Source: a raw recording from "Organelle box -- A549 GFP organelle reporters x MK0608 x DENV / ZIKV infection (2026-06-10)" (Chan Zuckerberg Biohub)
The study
Live A549 human lung adenocarcinoma cells carrying one GFP organelle marker and one mCherry virus reporter are imaged with or without dengue or Zika virus, and with MK-0608 (an inhibitor of viral genome replication) or its solvent DMSO.

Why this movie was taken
It is one of 16 fields of Zika virus plus DMSO (well C4), the infected arm without drug; companion movies cover uninfected and MK-0608 (30 µM) wells. Fields of one well may overlap and are not independent replicates. Top left: GFP-SEC61B (endoplasmic reticulum marker), maximum projection that may not span the whole cell depth. Top right: label-free phase, one plane. Bottom left: mCherry pAL17, a ZIKV translocation sensor; from general knowledge, not the record, such sensors are ER-anchored and designed to enter the nucleus once cut by the viral protease. Bottom right: merge, GFP green, mCherry magenta. Spinning-disk confocal, 0.352 µm per pixel. Four frames at 0, 6, 12 and 18 h after the first; virus was added a few hours before filming, exact time and dose not given. Gamma 0.7, fixed contrast; bright parts can saturate. No bleaching, drift or focus correction. Cells can move, divide or detach unseen between frames.

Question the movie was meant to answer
Do the ER marker, the sensor's location and the cells' appearance change over 18 h in this virus-treated well without drug, and if so, how and when?

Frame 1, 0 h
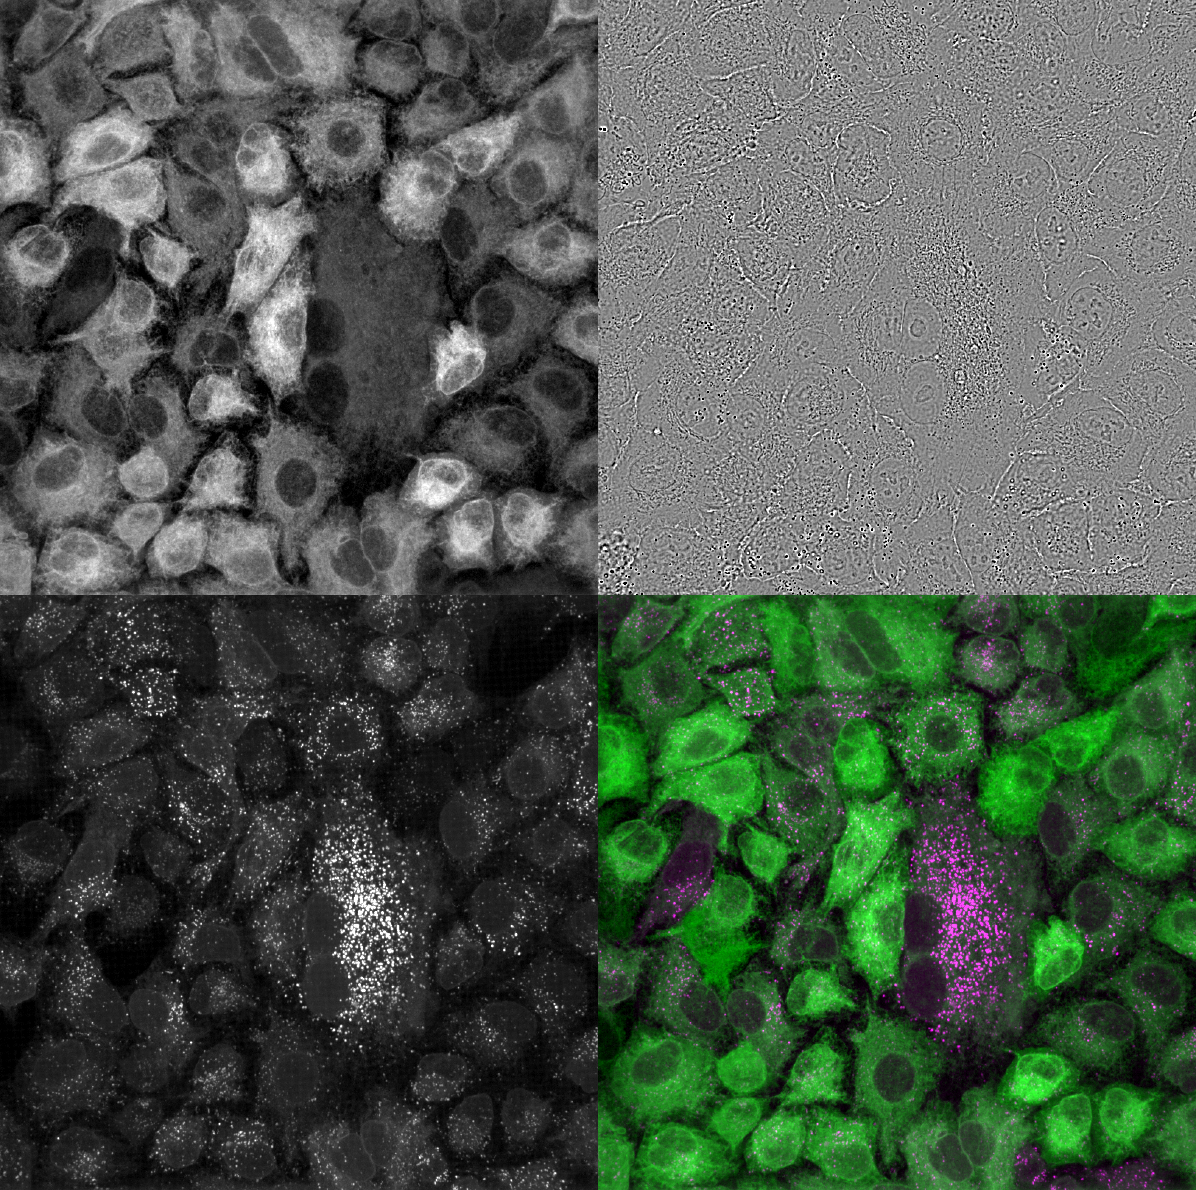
These A549 lung cells form a nearly confluent sheet, and Zika virus depends on the organelle marked here. SEC61B, part of the channel that threads new proteins into the ER, outlines a network continuous with the nuclear envelope. In other work, Zika translates its polyprotein at this membrane, cuts it with its NS2B-NS3 protease and remodels the ER into replication compartments. The mCherry sensor should report that protease by moving from ER to nucleus. With only DMSO present, nothing blocks genome replication.

At this first time point, a few hours after virus was added, most cells still look structurally intact. SEC61B forms a fine cytoplasmic mesh and nuclear rims, without an obvious large perinuclear mass, and phase shows spread cells with nucleoli. Marker levels differ widely between neighbours, probably reflecting uneven transgene expression.

The sensor is faintly diffuse and concentrated in cytoplasmic puncta; no nucleus stands out strongly above its cytoplasm, so widespread cleavage is not evident. The puncta are most abundant in a very large binucleate cell with little SEC61B. They may be lysosomes retaining degradation-resistant mCherry, or sensor aggregates, and do not themselves indicate infection. Early infection below the sensor's detection remains possible.

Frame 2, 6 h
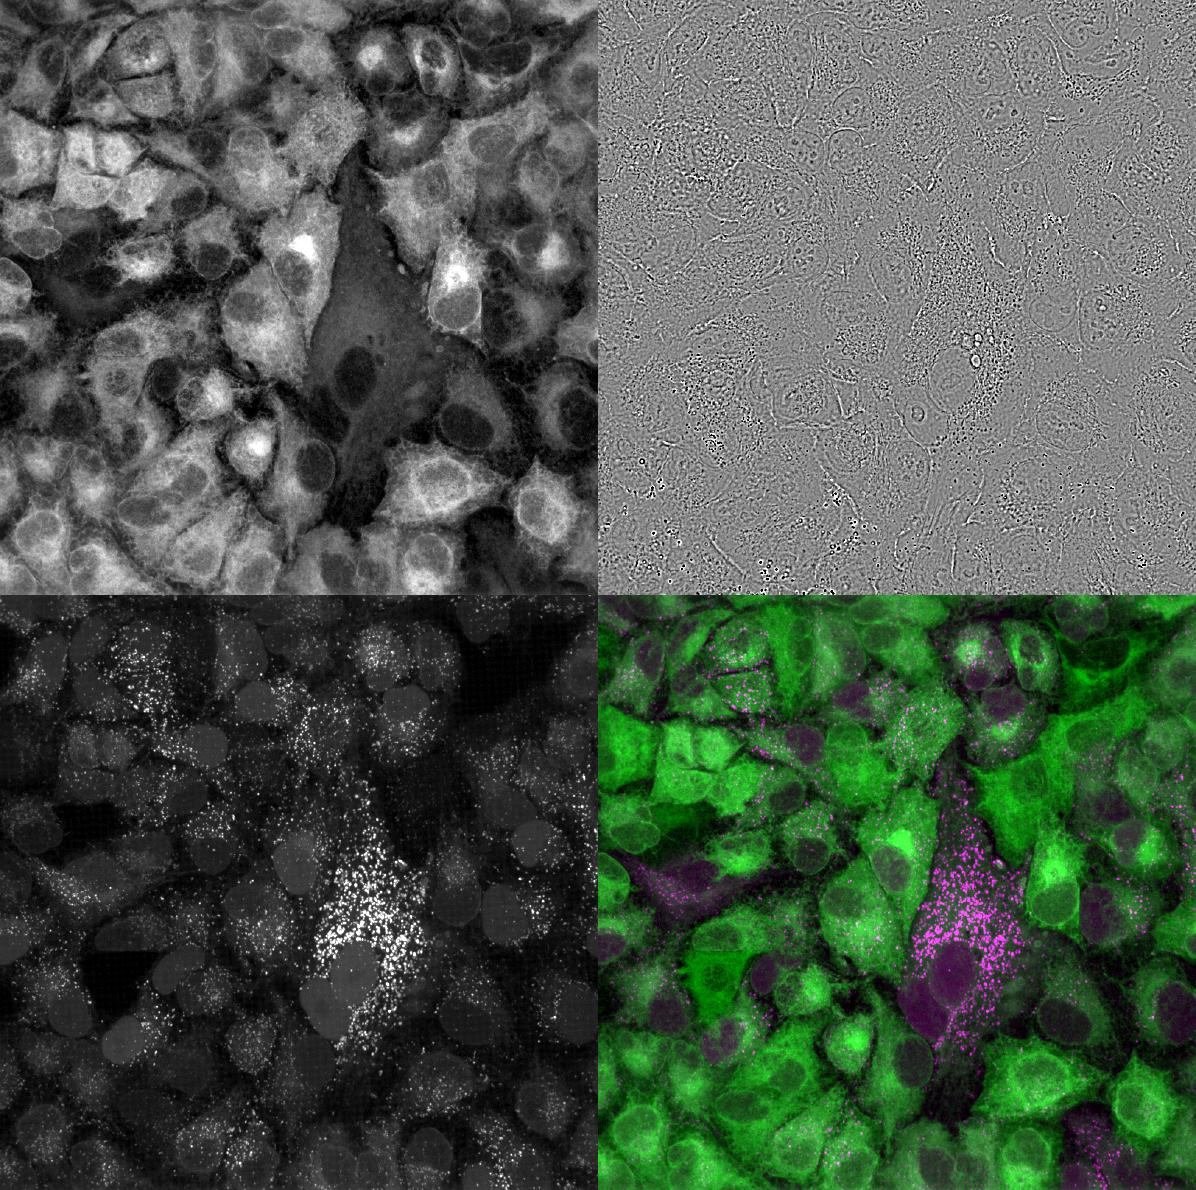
Zika protein production has probably become detectable in a first group of cells: about a dozen nuclei now carry smooth mCherry clearly above the surrounding cytoplasm, as expected if NS2B-NS3 is cutting the ER-anchored reporter. Both nuclei of the giant cell are among them, at nearly twice their 0 h level, whereas none stood out at 0 h. Most other nuclei still barely differ from their cytoplasm. A dengue reporter of this design likewise began moving to nuclei about 8 h after infection (PMC9640912). The cytoplasmic puncta persist, so that pool has not been emptied into nuclei.

The ER is reorganising too. In several cells SEC61B has gathered into a dense mass on one side of the nucleus, while other cells keep an even mesh. This probably reflects replication-associated membrane remodelling at different stages of infection, though stress or rounding could also concentrate ER. The two changes need not coincide: the giant cell has sensor-filled nuclei but no SEC61B mass. It has narrowed, and the few vacuoles it already held at 0 h are now more distinct and grouped beside one nucleus, so they are not clearly an effect of infection.

Most cells remain attached, so viral protein activity apparently precedes widespread death. An uninfected field and an MK-0608-treated infected field show little of either change at this time, which favours infection as the cause.

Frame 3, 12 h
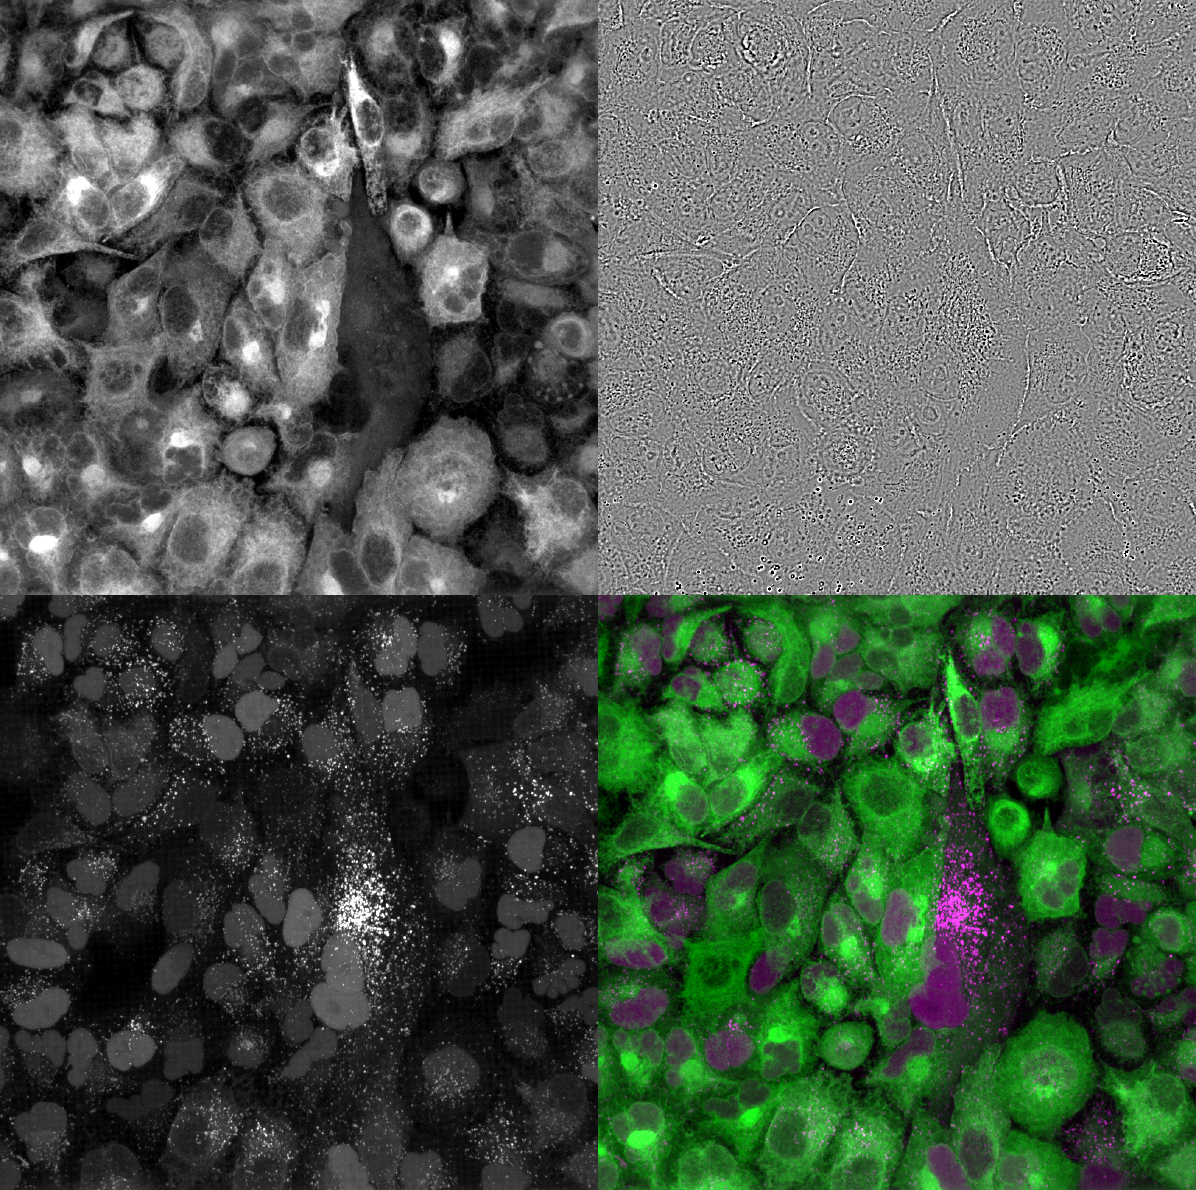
Viral protease activity is probably continuing and spreading through the sheet: sensor-filled nuclei are now much more numerous, and many are brighter than at 6 h, with the giant cell's nuclei about twice as bright. Cleaved mCherry may simply accumulate there, so brightness does not give the cleavage rate. Some nuclei still barely exceed their cytoplasm, consistent with later infection, no infection or low sensor expression.

ER consolidation has advanced too. Compact SEC61B masses now sit beside nuclei in many more cells, as when Zika's ER clusters grow, merge and converge on the nucleus into main replication compartments (PMC10754076). Many sensor-filled nuclei are indented or lobed, some against these masses, so the compartments may be pressing on them. Lobed nuclei are not specific, though: a few were visible in this field at 0 h, and uninfected A549 cells have them as well. Some cells with strong masses have only weak nuclear sensor, so the readouts remain imperfectly coupled.

The giant cell's puncta have become fewer and more tightly grouped beside its nuclei, perhaps as lysosomes cluster or less uncut sensor reaches them, and its vacuoles are no longer evident. A few cells are rounded, from division or stress, but most remain attached.

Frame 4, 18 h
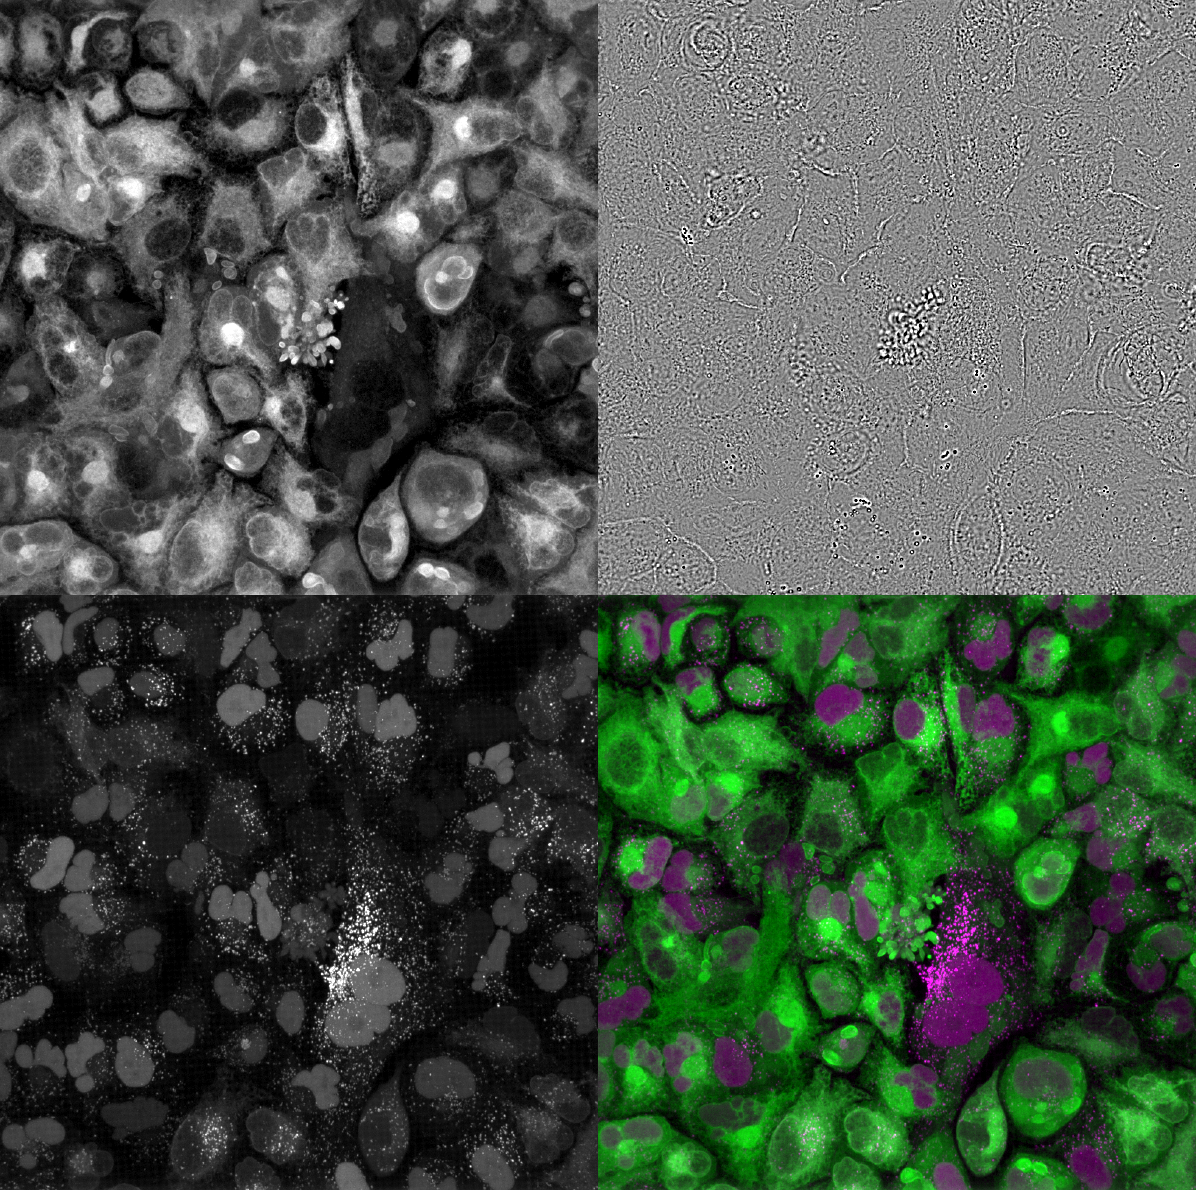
Infection-like damage is now reaching cell structure, with the first clear sign of death. Beside the giant cell, where a neighbour with a perinuclear SEC61B mass lay at 12 h, there is a cluster of SEC61B-bearing blebs that phase shows as a clump of granules. A cell has probably broken up by apoptosis or a related route. The cluster overlies a neighbour's intact ER, so the remains could also have drifted in; the six-hour gap hides their identity and the sequence.

Sensor relocation has meanwhile gone further. About 33 nuclei now exceed their surroundings at least threefold, against about 12 at 12 h, both because more nuclei are bright and because the ER-rich cytoplasm has lost sensor. That is what cutting of the anchored pool should produce. The giant cell's nuclei have levelled off, and some other nuclei remain dim.

The ER masses are often rounder and more compact, and more numerous. Many sensor-filled nuclei are deeply lobed; the giant cell's two nuclei are only notched and overlap each other. Replication membranes pressing on nuclei could explain this, but some lobing is normal for A549 cells, and small nuclear fragments in a few cells could be early breakdown. Several cells have also become smooth-edged, with bright, rimmed SEC61B bodies near their margins or around the nucleus. Most of these have sensor in the nucleus and little in the cytoplasm, so they are probably infected; the bodies could be ER whorls, blebs or engulfed debris.

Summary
Zika virus makes its proteins and copies its genome on the ER, which SEC61B outlines in these A549 cells. The mCherry sensor should stay ER-anchored until the viral protease frees it to enter the nucleus. At 0 h, a few hours after virus was added, most cells had a mesh-like ER, and no nucleus stood out strongly for sensor. By 6 h, about a dozen nuclei had filled with sensor, and in several cells the ER had gathered beside the nucleus, consistent with viral translation and membrane remodelling. By 12 h, sensor-filled nuclei were much more numerous and often brighter, ER masses were more common, and many filled nuclei were indented or lobed. By 18 h, nuclear contrast had risen again as the cytoplasm lost sensor, ER masses were rounder and more numerous, several cells were smooth-edged with bright SEC61B bodies, and one cluster of blebs suggested that a cell had died. Most of the sheet remained attached. Cells differed throughout, probably through unequal infection timing and reporter expression.

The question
All three features changed. Sensor entry began between 0 and 6 h in a minority of cells and was still increasing at 18 h: nuclei at least threefold above their surroundings numbered about 0 at 6 h, 12 at 12 h and 33 at 18 h. Compact ER masses rose from about 11 to 22, 33 and 46 by one automated count, in which the 0 h value is mostly background. Clear cell breakdown appeared only at 18 h. Companion fields support infection as the cause: two uninfected DMSO fields and one uninfected MK-0608 field showed no rise in sensor-filled nuclei or compact ER masses, and a second field of this infected well repeated both. In one infected MK-0608 field both came about 6 h later, so its 18 h resembled 12 h here. The drug therefore appears to delay rather than abolish these changes, suggesting that they depend on genome replication, but with only one treated field. Six-hour gaps hide the order of sensor entry and ER gathering.

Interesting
First, many sensor-filled nuclei become lobed, often around an ER mass. Replication compartments could press on them, but uninfected A549 cells also have lobed nuclei, and sensor filling makes the shape easier to see. The giant cell, which has no visible mass, shows only notched, overlapping nuclei. Confidence in a virus effect is moderate at best. Lamin, DNA and dsRNA imaging every few minutes, compared across arms, would test it.

Second, sensor puncta persist but dwindle: their area fell by about a third over 18 h and by about half in the giant cell, while uninfected fields showed no such loss. If the puncta are lysosomes storing degraded sensor, cleavage may cut off their supply; direct access by the protease is another possibility. Confidence is moderate for the decline, low for its cause. LAMP1 co-imaging and a protease-resistant sensor would separate these.

Third, the smooth-edged cells with bright SEC61B bodies at 18 h mostly have sensor-filled nuclei and a sensor-poor cytoplasm, and similar cells appear in the second infected field but not in the uninfected ones. They may be a late stage of infection in which ER collapses into whorls or is shed in blebs. Confidence is moderate for the link to infection, low for the nature of the bodies. Electron microscopy with NS3 staining would discriminate.

